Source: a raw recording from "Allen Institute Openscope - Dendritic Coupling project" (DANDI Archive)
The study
Mice were habituated to Gabor-patch sequences and natural movies, whose patterns were violated in later sessions. The collection was made to ask whether coupling between apical dendrites and somata depends on how well visual input matches predictions.

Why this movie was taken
It is one excerpt of many, not chosen for its content, from a session without reversed movies. An awake, head-fixed female mouse (621602, Rbp4-Cre;Camk2a-tTA;Ai93, 161 days old), free to run on a wheel, watches movies played forward. Layer 5 pyramidal neurons in the lateromedial visual area express GCaMP6f (brighter when calcium rises). Two-photon planes recorded together: left, nominal depth 13 µm, aimed at apical dendrites; right, 345 µm, aimed at cell bodies. A bright cell can ghost at the same spot in the other panel. Movies: 'worms' 0.8-9.8 s, 'Touch of Evil' 10.8-19.8 s, 'worms' 20.8-29.8 s, 'flower' 30.8-39.8 s, 'Touch of Evil' from 40.8 s; blank screen between. Mean running speed per 2.1 s ranges from 4 to 66 cm/s. Motion-corrected and denoised by the authors; 3 raw frames (11.2 Hz) averaged per frame, about 0.27 s apart, 0-42.55 s. Contrast is fixed but set separately per panel; scale not recorded; orientation uncertain.

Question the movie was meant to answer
When, if at all, does calcium change in each plane, and does any change relate to the other plane, the movies or running?

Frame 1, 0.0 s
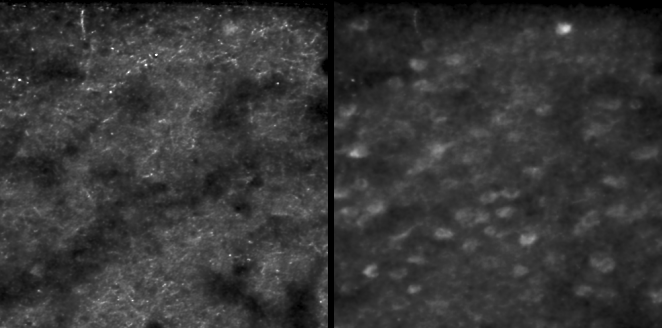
Layer 5 pyramidal neurons of the lateromedial visual area are caught here at two ends of their arbor. Near the pia, their apical tufts form a mesh of fine processes and bright puncta, where long-range feedback typically arrives in cortex. Deeper lie their somata, many of them rings because GCaMP6f stays in the cytoplasm and out of the nucleus, along with a few obliquely cut processes that are probably dendrites. Dark branching bands through the tuft layer are probably blood vessels, which carry no indicator.

In such neurons, spikes open voltage-gated calcium channels at the soma and can back-propagate, while tuft input can trigger local NMDA or calcium spikes. GCaMP6f reports either over tenths of seconds, so the two compartments may brighten together or apart. Running can also raise activity through arousal and neuromodulators.

The first movie has not yet started, so this is blank-screen activity. Most somata are dim; a few, including one very bright cell at the field's edge, stand out, but a single frame cannot separate firing from high expression or a filled, unhealthy cell. The vertical process faintly repeated at the same spot in the somatic plane is probably a ghost from the tuft plane, not coupling.

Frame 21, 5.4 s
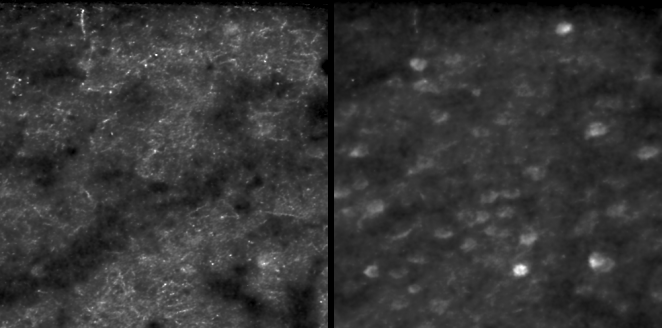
Within about a second of the 'worms' movie starting, individual layer 5 neurons begin to fire, probably in short bursts, each on its own schedule. A large soma near the lower right flares by 1.6 s, sags to less than half by 2.9 s, then climbs again to peak near 4.8 s, so it probably fires repeatedly. A lower-left soma flares at 2.1-2.4 s, and two small lower cells flare and fade by 3.5 s, when several upper somata rise; another jumps from dim to bright between 5.1 and 5.4 s. Most somata barely change. This sparse, staggered firing could reflect tuning to different movie moments, but one presentation cannot exclude spontaneous activity. The mouse averages only 5 cm/s from 2.1 to 4.3 s, so fast running is not needed for it.

In the tuft layer, a string of puncta lights at 1.3-2.1 s, a separate cluster at 2.9-3.5 s, and a few central pieces at 3.7-4.0 s, each fading within about half a second. They could be branch-restricted calcium entry, but a thin plane through several tufts would give the same scattered pieces; in primary visual cortex under 3% of layer 5 tuft events were restricted to one branch (PMC6974354). Soft blobs there matching active somata are probably ghosts, not coupling.

The bright edge cell stays nearly constant, favouring high baseline indicator over firing.

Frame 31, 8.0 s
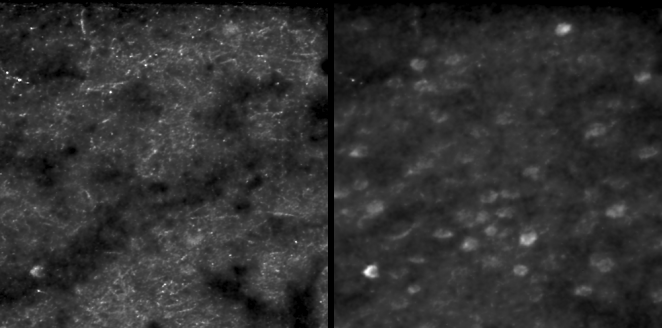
The tuft layer now produces its most widespread event so far. Between 5.4 and 5.9 s, separate dendritic segments start to light, and by 6.2 s they are scattered across the field. The brightest form a branched group in the lower part of the layer. Most have dimmed by 7.2 s. Their shared timing suggests calcium entry through much of one neuron's tuft, or several tufts together. A dendritic calcium spike, back-propagating bursts or both could do this.

Among somata, a diffuse cell and one near the edge brighten at about 6.2 s, and another diffuse cell at 6.7 s. They are candidate partners, but timing alone cannot link them. Streaks in the somatic plane matching tuft branches are probably ghosts.

Two other somata then fire, one by 7.2 s and another between 7.2 and 7.5 s, without a comparable tuft event. The earlier bright cells have decayed, so their firing has slowed or stopped. Movie content and running remain unresolved as drivers.

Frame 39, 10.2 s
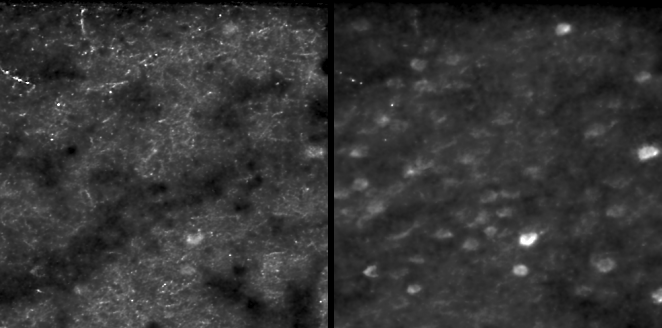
Layer 5 somata keep firing in turn, and some rise as the movie gives way to blank screen at 9.8 s. One compact soma climbs from 8.3 s, peaks near 8.6 s and fades slowly. The larger cell just above it jumps between 9.1 and 9.4 s and is brightest at 9.6-9.9 s, with a short process beside it also brightening, so calcium probably rises in its proximal dendrite too. A lower-right ring cell flares at 9.6 s. A soma at the field's edge stays dim through 9.9 s, then is bright at 10.2 s, when a few others rise weakly. These could be responses to movie offset, but spontaneous firing or running, now averaging 56 cm/s, fits equally well.

In the tuft layer, the string of puncta at the edge strengthens from 8.3 s and stays bright, suggesting prolonged local calcium elevation. A separate small group lights by 9.9 s. The strong somatic events bring no field-wide tuft event; their soft counterparts there are probably ghosts. This shows local dendritic activity, but cannot establish uncoupling because each soma's tuft is unidentified.

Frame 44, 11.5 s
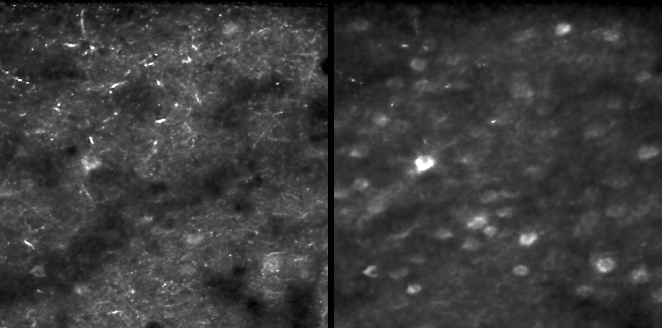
Calcium now rises sharply in both compartments at once, about 0.4-0.7 s after 'Touch of Evil' begins at 10.8 s. One soma in the left half of its plane shows only a faint rim at 11.2 s and is among the brightest cells by 11.5 s, which suggests a strong burst. Over the same step, many separate tuft segments light across the upper and left parts of their layer, while the fine mesh between them barely changes. That sparse pattern fits calcium filling one or a few neurons' tufts, through back-propagating spikes, a dendritic calcium spike or both.

This soma is a good candidate partner, but several others rise more weakly at 11.5 s and no connecting trunk is visible. The sampling cannot say which compartment led. The soft tuft-layer blob matching the soma is probably its ghost.

Two smaller somata had brightened by 10.7 s, before the movie began, so its onset did not trigger them. The earlier edge soma and string of puncta fade.

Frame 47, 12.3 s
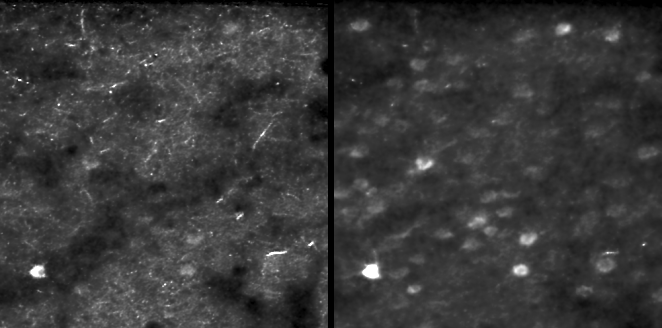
Activity passes to another layer 5 neuron while the first burst subsides. The soma that fired at 11.5 s holds its calcium at 11.8 s, then dims clearly by 12.3 s as most of the upper and left tuft segments also fade. That parallel decay keeps it a candidate partner, but it is not unique: a soma in the central cluster rises at 11.5 s, peaks with the tuft at 11.8 s and fades alongside it, as does an upper right-edge soma. Several left-hand segments also lit at 3.2-3.5 s without the upper ones, so the event probably combines more than one neuron's tuft.

Near the lower left edge, another soma climbs from a dim crescent to very bright by 12.0 s and stays there. A thin process above it becomes visible, so calcium probably rises in its proximal dendrite too, as expected from a strong burst. Its compact counterpart in the tuft layer is probably a ghost.

A different set of tuft branches lights on the right: one by 12.0 s, more by 12.3 s. This is local or single-neuron tuft activity, but its parent is unclear, since other somata also rise by 12.3 s. These staggered responses within one movie suggest no single shared onset response.

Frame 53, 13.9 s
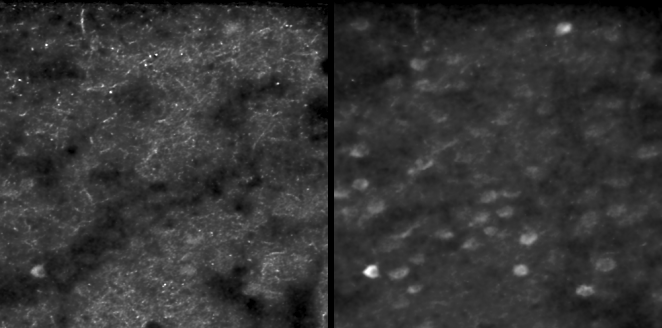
Tuft calcium clears while layer 5 somata continue to fire in turn. The right-hand tuft branches stay lit through 12.6 s, then the long one dims by 12.8 s and the rest have nearly returned to baseline by 13.1 s. The lower-left soma falls more slowly, and its dark nucleus reappears as the cytoplasmic signal drops. Thin dendrites generally clear calcium faster than somata, but briefer calcium entry could also explain the difference.

A soma in the lower middle, already rising at 12.3 s, peaks around 12.6-12.8 s, probably from a burst, and decays by 13.4 s. It overlaps the tuft event but outlasts it, making it only a weak candidate partner. A small soma nearby peaks at 12.8-13.1 s; two left-hand somata rise by 13.4-13.6 s and another at lower right by 13.9 s, all without field-wide tuft brightening. This succession continues mid-movie, so onset alone is unlikely to drive it. The mouse has slowed from a mean of 43 cm/s to 4 cm/s, its slowest spell, so fast running does not explain the later cells; movie content and spontaneous firing remain possible.

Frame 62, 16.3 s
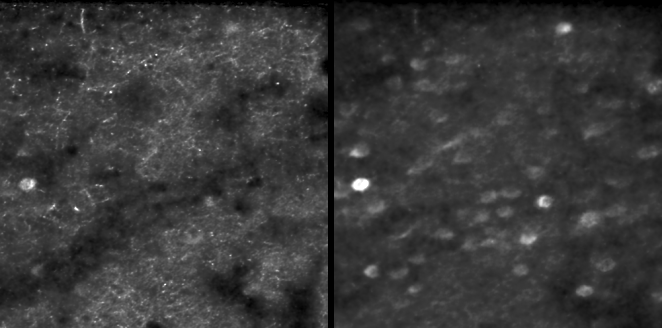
One layer 5 neuron fires very strongly on its own, then several others become active closer together. The lower-right soma, just rising at 13.9 s, is intensely bright by 14.2 s, holds until 15.0 s, and is mostly decayed by 16.1 s, as expected from a strong burst followed by calcium clearance. A small group of tuft puncta on the left lights at 14.2-14.7 s and fades by 15.0 s. This brief, local signal overlaps the soma's burst, but nothing shows they belong to one cell.

A left-edge soma rises at 15.5 s and peaks at 15.8 s; its lower neighbour follows, climbing to very bright by 16.1-16.3 s while the upper one already fades. A central soma, nearly invisible at 15.5 s, appears as a ring and strengthens by 16.3 s, when a diffuse cell to its right and an oblique process also brighten. This near-coincidence, over 5 s into the movie, could reflect a scene; chance remains possible. Speed stays low, averaging 4 and then 16 cm/s, so a bout of fast running is an unlikely cause.

At 16.3 s a few lower-left tuft segments light, with unknown parentage. The round tuft-layer blob matching the brighter left-edge soma is probably its ghost.

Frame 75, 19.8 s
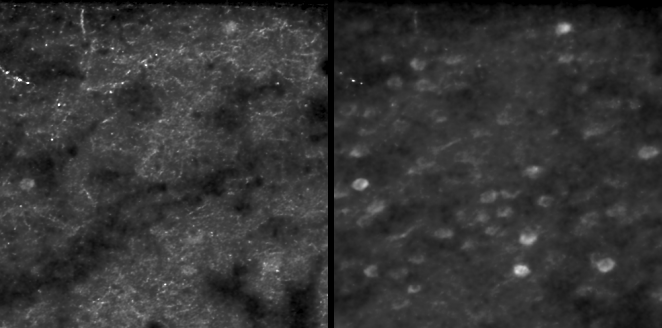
Layer 5 neurons keep firing one after another through the end of 'Touch of Evil', with very different durations. The left-edge soma stays bright through 18.7 s, longer than one burst would usually last, so it probably kept spiking before fading by 19.8 s. The central ring-shaped soma fades by 18.2 s and rises again at 19.0 s. The lower-right ring cell is dim at 17.4 s, intensely bright by 17.9 s, then decays steadily, as after a strong burst. A right-edge soma peaks at 19.0 s. A lower-middle soma is bright by 19.5 s, before the movie ends, so it is no offset response.

In the tuft layer, the lower-left segments fade by 17.4 s as a row of upper-left segments lights, staying bright until about 18.5 s. An upper-right soma far from them rises and falls over the same seconds. Both also lit briefly near 3.5 s, which makes this a better soma-tuft match than timing in a single event, though no connecting trunk is visible. The left-edge string of puncta relights by 19.0 s and persists through 19.8 s, suggesting sustained or repeated local calcium entry; sharp puncta matching it in the somatic plane are probably its ghost. The strongest somatic burst brings no widespread tuft event, and movie content and running remain unresolved.

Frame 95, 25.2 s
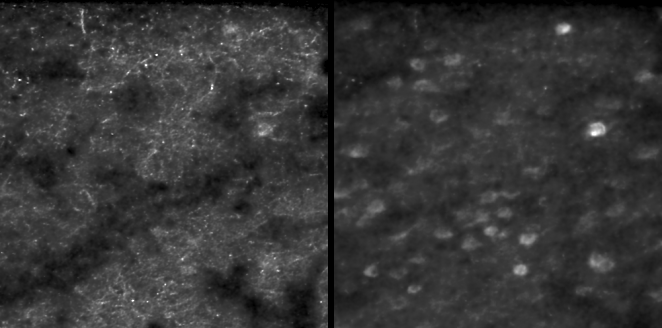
Layer 5 neurons fire hard before the repeat of 'worms' begins. By 20.6 s, in the blank screen, a left-edge soma and a lower-middle soma saturate, while two tuft groups light at the lower left and upper right edges. The offset of 'Touch of Evil' could have triggered this, as could running or spontaneous firing, but not the 20.8 s onset. By 21.7 s the left-edge soma has mostly decayed; the lower-middle one fades more slowly and flares again at 23.3 s, so it is active in both blank and movie.

At 21.9-22.2 s a long tuft segment right of centre lights with short upper pieces, although no soma in view newly flares. This could be local dendritic calcium entry, or tufts of neurons whose somata lie outside the plane. An upper-left soma then bursts at 22.7-23.0 s with little tuft activity. At 23.3-23.8 s the tuft layer has a widespread event, with segments lit at left, centre, top and right, as two lower somata, the lower-right soma, a right-hand soma and upper cells rise together. The upper-right soma and the upper-left segments that paired at 17.4 s brighten together again. The right-hand soma remains bright at 25.2 s.

The lower-right and right-hand somata both fired strongly in the first showing, and now do so at overlapping movie times. The lower-right one nearly regains its earlier peak but falls to less than half within about a second.

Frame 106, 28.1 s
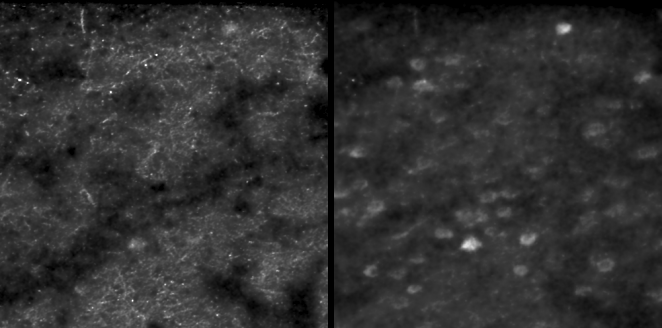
Layer 5 calcium now follows part of the sequence of the first 'worms' showing, evidence for a stimulus-locked component. The same lower-middle soma fires at 25.4 s as fired at 5.4 s, the same phase. The same right-edge soma then flares by 26.0 s and the same diffuse cell at 26.2-26.5 s, each within about half a second of its earlier phase. In the tuft layer, an upper segment that lit at 5.9-6.2 s relights at 25.4-25.7 s, and the branched lower segment relights at 26.2-26.5 s. Other segments do not return, and the tuft event is smaller and more drawn out, so locking is partial. Running averaged about 40 cm/s both times and could still contribute.

The segments light in turn: the upper one fades as the lower branch lights, and a lower-right one follows at 26.8-27.0 s, suggesting several local events or different neurons rather than one synchronous tuft spike. Left-edge puncta stay faintly lit.

Between 27.0 and 27.6 s, a pyramid-shaped soma and an upper-left soma jump sharply, probably by bursting, with no comparable tuft event. The two somata that fired at this phase earlier were different cells, so this part did not repeat. The soft tuft-layer blob matching the pyramid-shaped cell is probably its ghost.

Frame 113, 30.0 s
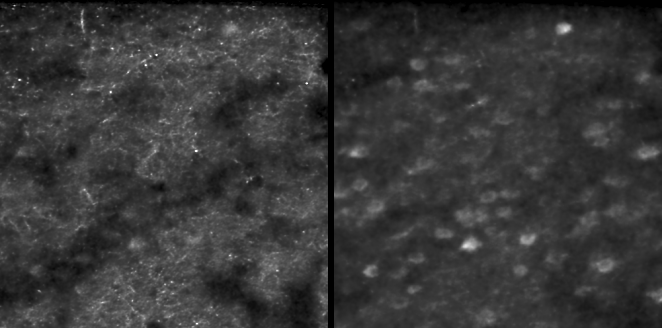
Layer 5 neurons fire in turn through the end of 'worms', then several rise together as the screen goes blank. The pyramid-shaped soma, decaying until 28.4 s, flares again by 28.9 s, so it probably fired a second burst. An upper right-edge soma and a small soma beneath a large diffuse cell brighten alongside it, then fade. The lower-right ring cell builds more slowly and peaks near 29.7 s.

In the tuft layer, only isolated puncta light, near the right edge by 28.9 s and centrally by 29.4 s, and both persist. This suggests local calcium entry, again without a field-wide event during strong somatic firing. The blob tracking the pyramid-shaped cell is probably its ghost.

At 30.0 s, about 0.2 s after offset, a right-edge soma, a left-edge soma and an oblique process, probably a dendrite, brighten. An edge soma also rose just after the first offset, so an offset response is plausible, but late movie content, running or chance could explain it.

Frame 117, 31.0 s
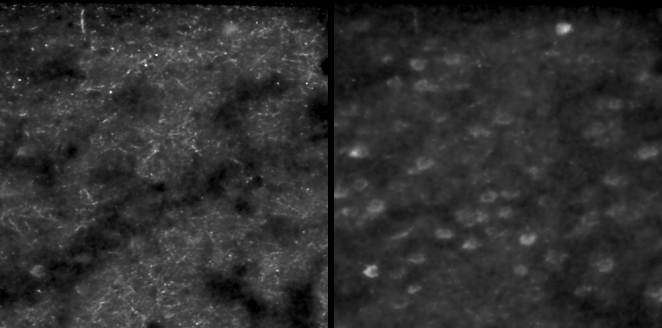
Layer 5 firing continues through the blank screen, but passes between cells rather than forming one synchronous offset response. The right-edge soma peaks at 30.2 s, about 0.4 s after the movie ends, then drops quickly, while the oblique process dims by 30.5 s, as after brief calcium entry. The lower-left soma jumps at 30.5 s, probably with a burst, and holds its calcium through 30.8 s before easing. Its rise precedes 'flower' at 30.8 s, so that onset did not cause it. A delayed offset response, running or spontaneous firing could. The left-edge soma stays bright, probably through continued spiking, and the pyramid-shaped soma keeps clearing calcium.

The tuft layer quiets: the central punctum fades by 30.5 s and the right-edge one more slowly, with no widespread event accompanying the lower-left burst. The soft blob tracking that soma is probably its ghost. By 31.0 s both planes darken, including the unlabelled vessels, so this is probably reduced background light, not a fall in calcium. No clear response to 'flower' has appeared yet, only 0.2 s in.

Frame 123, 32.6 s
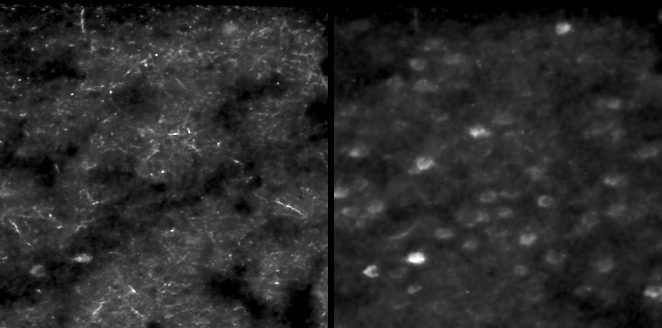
Layer 5 neurons now become active in both compartments soon after 'flower' begins. By 31.6 s, about 0.8 s after onset, two lower somata jump from dim to bright, probably by bursting, as central and left tuft segments light. By 31.8 s segments are scattered across the upper, central and left tuft layer, and an upper-central soma and a right-edge soma have risen. 'Touch of Evil' was followed by a two-compartment rise at a similar delay, but in an almost entirely different set of segments and somata, so this is not one generic onset response; a response to the early scene is plausible. Mean speed also changes here, from 15 to 43 cm/s across 31.9 s, so a running bout could contribute.

The tuft activity then moves: most upper segments fade by 32.1-32.4 s while lower branches light, and a right-hand branch follows by 32.6 s, suggesting several neurons or local events. The central segments fade at 32.4 s and relight at 32.6 s, while the upper-central soma dips slightly and recovers, making it a tentative partner.

One lower soma stays bright through 32.6 s, probably from continued spiking; the other decays along with the upper segments. Its tuft-layer blob is probably a ghost.

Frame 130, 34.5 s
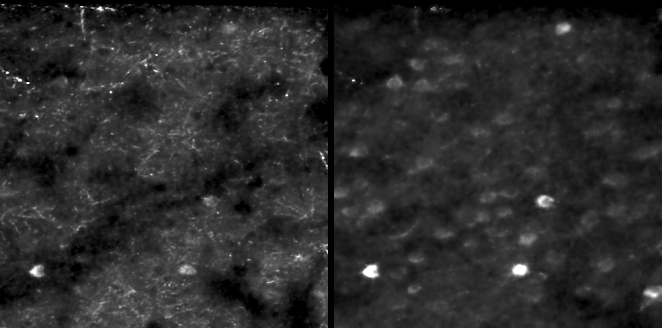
The layer 5 response early in 'flower' subsides, and firing passes to other neurons. Central tuft segments strengthen at 32.9 s, others join at 33.2 s, and most fade by 33.7 s. A left-central soma also peaks at 32.9 s and decays alongside them. It is the cell that burst at 11.5 s, when these segments stayed dark, so it is a weaker partner than its timing here suggests. The right-hand tuft branch clears sooner.

The lower-left soma climbs from 33.2 s and saturates by 33.5-34.0 s, its nucleus masked, probably from a strong burst. The tuft layer is dimming at 33.7 s, with a few earlier segments still fading and this cell's probable ghost, so strong somatic calcium is not accompanied by visible new widespread tuft recruitment.

From 34.0 s, beaded tuft segments light along two field edges and stay bright, followed by a right-edge branch. Over the same interval a lower-middle soma goes from ring to saturated, a right-of-centre soma rises, and an upper-left soma begins to by 34.5 s. This overlap, over 3 s into the movie, could reflect a later scene, running or chance; no link to those segments is visible.

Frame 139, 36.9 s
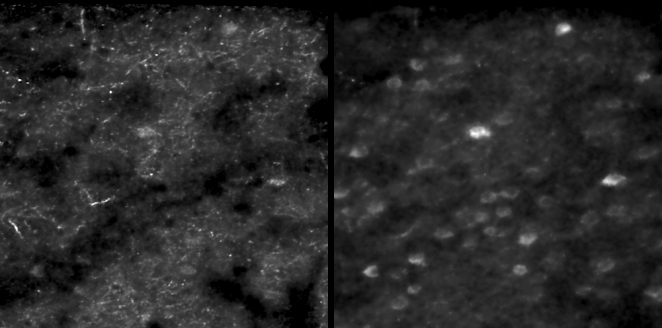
Layer 5 activity lulls and then restarts, partly in neurons that fired early in 'flower'. The upper-left soma jumps to saturation at 34.8 s, probably with a burst, and has mostly decayed by 35.9 s. The lower-middle soma's dark nucleus reappears by 35.3 s as cytoplasmic calcium falls, while the lower-left soma clears more slowly. In the tuft layer, the upper- and right-edge segments fade by 35.3 s, but the left-edge puncta remain lit until about 35.9 s, suggesting more prolonged local calcium entry.

About 5.3 s into 'flower', at 36.1 s, a right-hand soma and a small lower soma rise; a central soma follows at 36.4 s. The lower and central somata are the ones that fired at 31.6-31.8 s. Two lower-left tuft segments that lit then also relight at 36.4 s and peak at 36.7 s, with the central soma. That soma also shared their dip at 32.4 s and partial return at 32.9 s, whereas the lower soma stayed bright through the dip, so the central soma is now the better partner. The central segments provisionally matched to it earlier stay dark, which argues against that pairing. No connection is visible, and soft tuft-layer patches matching the central and right-hand somata are probably ghosts. A scene change, running or chance could explain the clustering.

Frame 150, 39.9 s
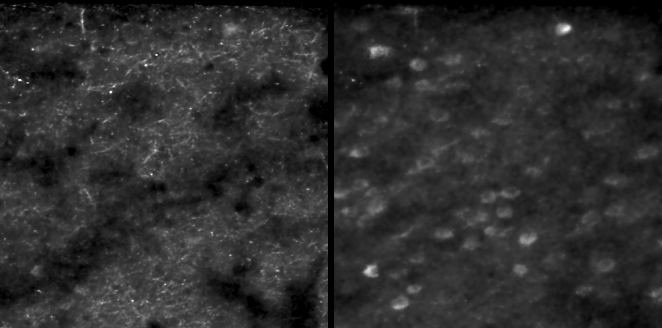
Layer 5 activity thins out late in 'flower', then returns in a few somata before the screen goes blank. The two lower-left tuft segments clear by 37.2 s as the central soma drops. The right-hand soma is still fairly bright then, so the central cell remains the better, but unproven, partner. This quiet stretch includes the mouse's fastest running, averaging 66 cm/s from 36.2 to 38.3 s, so speed alone does not raise activity across these cells.

A small soma in the lower cluster flares at 38.5-38.8 s and fades by 39.3 s. At 39.1-39.3 s a bottom-left soma saturates, probably from a burst, while the lower-left and a small left-hand soma rise; only the lower-left one stays bright. An upper-left soma is newly bright at 39.9 s but had begun rising by 39.6 s, before the 39.8 s offset, so the offset did not start it.

In the tuft layer, only the left-edge puncta are prolonged, lit from about 37.5 to 39.1 s, again without widespread recruitment during the somatic bursts. Vessels lighten at 39.9 s, reversing the earlier darkening, which fits stray screen light rather than calcium.

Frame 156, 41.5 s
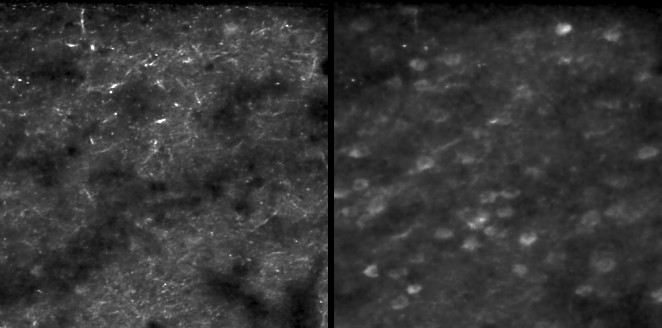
The same layer 5 tuft segments light again just after 'Touch of Evil' begins, strong support for a stimulus-locked response. Between 41.2 and 41.5 s, 0.4-0.7 s after onset, scattered segments brighten across the upper and left parts of their layer, and most sit exactly where segments lit at 11.5 s. 'Flower' evoked a similarly timed rise in different segments, so this is specific to the movie rather than a general onset response. Several somata rise together, including the central-cluster soma and the upper right-edge soma that also rose at 11.5-11.8 s. The left-half soma that burst at 11.5 s responds only weakly, although the tuft pattern is recovered, which weakens it as the partner. Running was brisk around both onsets and could contribute, though equally brisk running elsewhere did not light this set. Streaks in the somatic plane matching tuft segments are probably ghosts.

Earlier, two right-edge somata jump by 40.1 s, about 0.3 s after 'flower' ends, peak near 40.4 s and decay. The upper one also fired 0.2-0.4 s after both 'worms' offsets, so an offset response gains support, though it rose before the first 'Touch of Evil' offset. A sharp tuft process at the same edge brightens and fades with it now, but stayed dark during its firing at 10.2 and 30.2 s, so it is an unlikely partner; the soft blob beside it is probably a ghost.

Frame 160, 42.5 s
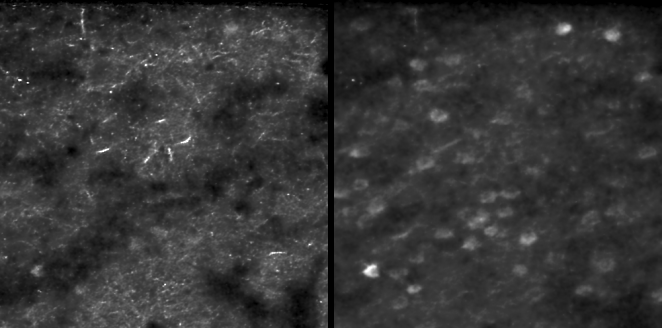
The layer 5 response to the 'Touch of Evil' onset peaks, then passes to new neurons and tuft branches. By 41.7-42.0 s, 17 of the 23 sharp upper and left tuft segments seen in the first showing have relit, at the same 1 s delay. The central-cluster soma peaks with them at 41.7 s, as it did at 11.8 s, and showed no comparable event in between; a left-hand soma peaks too, and a diffuse upper cell flares. This makes the central-cluster soma the best timing match, though cells sharing the visual drive would also coincide.

Another left-half soma appears as a ring at 41.7 s, masks its nucleus by 42.0 s, probably by bursting, and is a dim ring again at 42.5 s. A second group of short central tuft branches lights with it at 42.0 s and peaks at 42.3 s. The same soma burst at 23.0 s while those branches stayed dark, so it is an unlikely partner. The upper right-edge soma follows them more closely.

The lower-left soma jumps at 42.5 s alongside a lower-right branch. Both are the ones that lit at 12.0 s, so this part repeats too, about 0.5 s later after onset. Two showings support stimulus locking, with running unresolved. The soma-plane streak tracking a tuft segment is probably its ghost.

